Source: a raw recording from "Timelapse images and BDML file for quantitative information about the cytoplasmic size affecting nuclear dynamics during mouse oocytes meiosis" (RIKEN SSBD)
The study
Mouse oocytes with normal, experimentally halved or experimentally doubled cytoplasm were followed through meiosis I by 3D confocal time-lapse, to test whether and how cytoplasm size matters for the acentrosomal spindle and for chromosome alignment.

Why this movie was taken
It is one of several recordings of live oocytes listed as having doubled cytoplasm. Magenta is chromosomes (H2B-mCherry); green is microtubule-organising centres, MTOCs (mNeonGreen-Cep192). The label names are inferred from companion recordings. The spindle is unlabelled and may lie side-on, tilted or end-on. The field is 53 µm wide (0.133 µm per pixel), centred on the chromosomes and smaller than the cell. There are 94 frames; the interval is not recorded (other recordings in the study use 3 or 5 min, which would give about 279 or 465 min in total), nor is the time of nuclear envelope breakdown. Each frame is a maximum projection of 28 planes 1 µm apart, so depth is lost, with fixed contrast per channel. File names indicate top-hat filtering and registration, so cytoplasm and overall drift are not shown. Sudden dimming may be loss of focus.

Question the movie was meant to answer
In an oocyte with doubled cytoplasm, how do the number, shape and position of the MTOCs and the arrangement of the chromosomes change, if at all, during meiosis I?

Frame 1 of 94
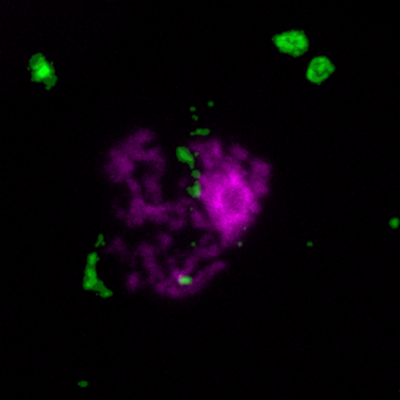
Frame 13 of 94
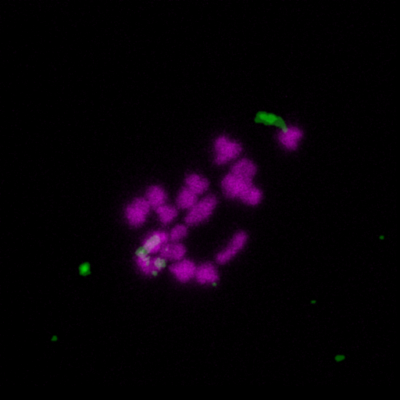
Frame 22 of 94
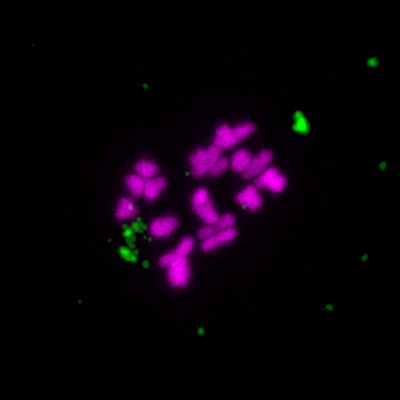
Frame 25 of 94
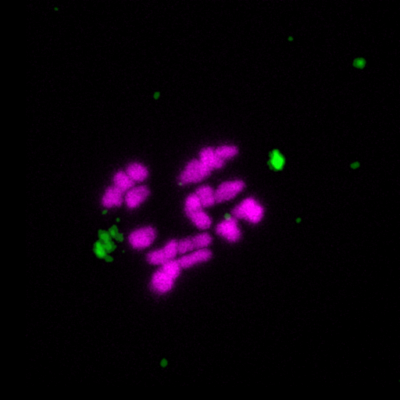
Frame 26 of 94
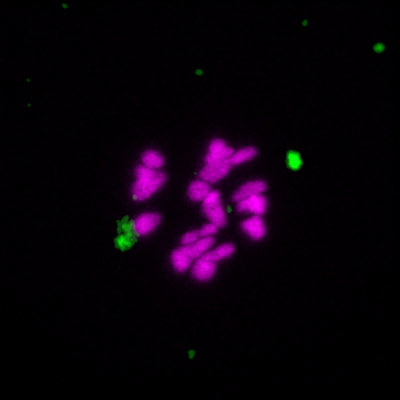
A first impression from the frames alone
MTOCs are in two groups from the start, with no visible multipolar stage, and pole separation reaches its metaphase value long before alignment. Seen: two Cep192 groups flank the chromatin at frame 3 and persist as the poles. Their separation reaches 24-27 µm by frames 13-22, as wide as at metaphase (frames 64-92), while the bivalents are scattered. Established: normal mouse oocytes usually pass through a ball-like stage with MTOCs all around it before slow bipolarisation. Inference: the few MTOCs attached to the nucleus at breakdown may set the axis, and spindle length may be fixed independently of congression. Early stretching with few attachments could also explain why bivalents were first spread along the axis. Microtubules are unlabelled, so two MTOC groups do not prove a bipolar microtubule array.

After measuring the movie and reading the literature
Two spindle-pole groups form unusually early in one oocyte
In one of four enlarged mouse egg cells the spindle-organising material was already in two tight opposite groups about when the nucleus broke down, and the groups were as far apart as at the later chromosome-plate stage while the chromosomes were still scattered; why it does so was not tested.

The tests that would settle cause are missing: microtubules are unlabelled, only projections exist, one sparse control was opened, and MTOC number or placement was not manipulated. What follows separates what is seen from what is guessed.

Mouse oocytes lack centrosomes. Their microtubule-organising centres (MTOCs) usually fragment around the chromosomes and are slowly sorted to two poles. In L10, frame 1 shows a crescent, two upper pieces and a lower focus by eye, although the clustering already scores two groups with 90% of the signal. In frames 2-11 two compact groups hold 97-100%. This is 1 of 5 movies. L4 has four or five bodies, L13 three or four groups, L5 a ribbon with minor pieces, and control MTOCs lie all round. Separation relative to group size is 8.2 in L10 and 2.0-2.8 elsewhere; cluster count alone would not separate L5 or the control. L10 itself has a third focus at frames 12-16.

The two main bodies are 24 um apart at frame 13 and 28 um at frames 16-20, against 24-26.5 um at the plate stage, while bivalents are most spread at frame 17. Full distance before gathering is seen in 2 of 4 doubled oocytes (L10, L4). L5 falls short, L13 turns end-on, and the control is at 15-18 um when its later value is about 24 um. L4 shows that a two-group start is not needed.

Doubling does not explain the two-group start, absent in three doubled sisters. A chance arrangement of few nuclear MTOCs is the simplest reading, but amount is not excluded: L10 has the least Cep192 near chromatin at frames 6-10, and large Cep192 bodies off the nucleus. L10 scatters its chromosomes least of the doubled set, equal to the control, and gathers first where timing is usable; that is one cell against two.

Projection shortens tilted distances and can merge groups in depth; two groups lasting through turning make this less likely, not impossible. Filtering before deposit could have removed dim MTOCs.

The nearest paper I opened shows that forced early bipolarity (kinesin-14) scatters chromosomes along an extended spindle. Left as new is one oocyte without that manipulation. The probable source paper, Kyogoku and Kitajima 2017, was unavailable and may already plot these data. Observation partly confirmed; axis setting plausible but untested; spindle length being independent of congression is untested beyond its timing.

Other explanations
1. A microtubule ball is present and the groups ride on it. Untested (no tubulin); chromatin is compact at f3-8. About 50%.
2. Projection: groups overlapping in depth. Against: two groups persist as the chromatin turns over f2-11 and f17-54, and the same projection shows 3-4 groups in L4 and L13. Cannot be excluded without the stacks. About 15%.
3. Dim MTOCs lost through top-hat filter, fixed contrast or the dimming at f8-12. Against: same count at three thresholds and in brighter f2-6. But thresholds cannot recover what was filtered out before deposit. About 15%.
4. Little Cep192 on the nucleus rather than its placement: for, lowest area at f6-10 and large off-nucleus bodies. About 40%, overlapping explanation A.
5. Doubled cytoplasm. For the two-group start: absent in 3 of 3 doubled sisters, about 5%. For the stretch: 3 of 4 doubled spread chromosomes more than the one control, but L10 itself does not (7.7 v 8.0 um), and the control has 17 frames, one in six. About 40%.
6. Earlier dispersal missed before frame 1. Frame 1 chromatin still looks nuclear (by eye). About 10%.

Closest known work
Nearest: PMC5797964 (Bennabi 2018; opened passages). Kinesin-14 HSET overexpression gives rapid bipolarisation (1 h 19 min v 4 h 3 min), skips the microtubule ball and scatters chromosomes pole to pole. Same: pole distance long before alignment, with scattered chromosomes. Differs: no HSET change here, microtubules unseen, L10 aligns and reaches anaphase. Left as new: one oocyte without that motor manipulation, with a compact two-group start, that scatters least of its doubled set.
PMC4501430 (Clift & Schuh 2015; opened): 3+-2 MTOCs near chromosomes rise to a maximum of 26+-11 fragments and then merge at two poles. L10's few starting bodies fall in this normal range; its lack of visible dispersal differs.
PMC12457643 (opened passages): control spindles start spherical, MTOCs progressively enriched at poles.
PMC12214816 (opened passages): bipolarisation precedes stable attachments, which later limit elongation; NDC80-9D oocytes over-elongate. It cites Courtois 2021, PMC8024892 (tried, not available).
PMC7253481 (opened passages): kinetochore-dependent bipolarisation; background.

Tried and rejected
- Cluster count as the discriminator: by it L5 scores 1-2 groups through f20 and the control's second sampled frame scores two, so the count does not separate them from L10; chained ribbons and rings cause this. L4 also scores one cluster at f2-5 in a check. The separation/rms ratio and the images do separate them.
- The 7 um mask lost the poles late in L10 and L4 (0.5-2 um at f85-90 and f70); discarded for the wider mask.
- Second-pass printing was cut off, so control values come only from a check.
- L13 later separations (8-16 um) are end-on and not used as lengths.
- No statistics of doubled v control (4 v 1).
- PMC8024892 and PMC5716262 not available.

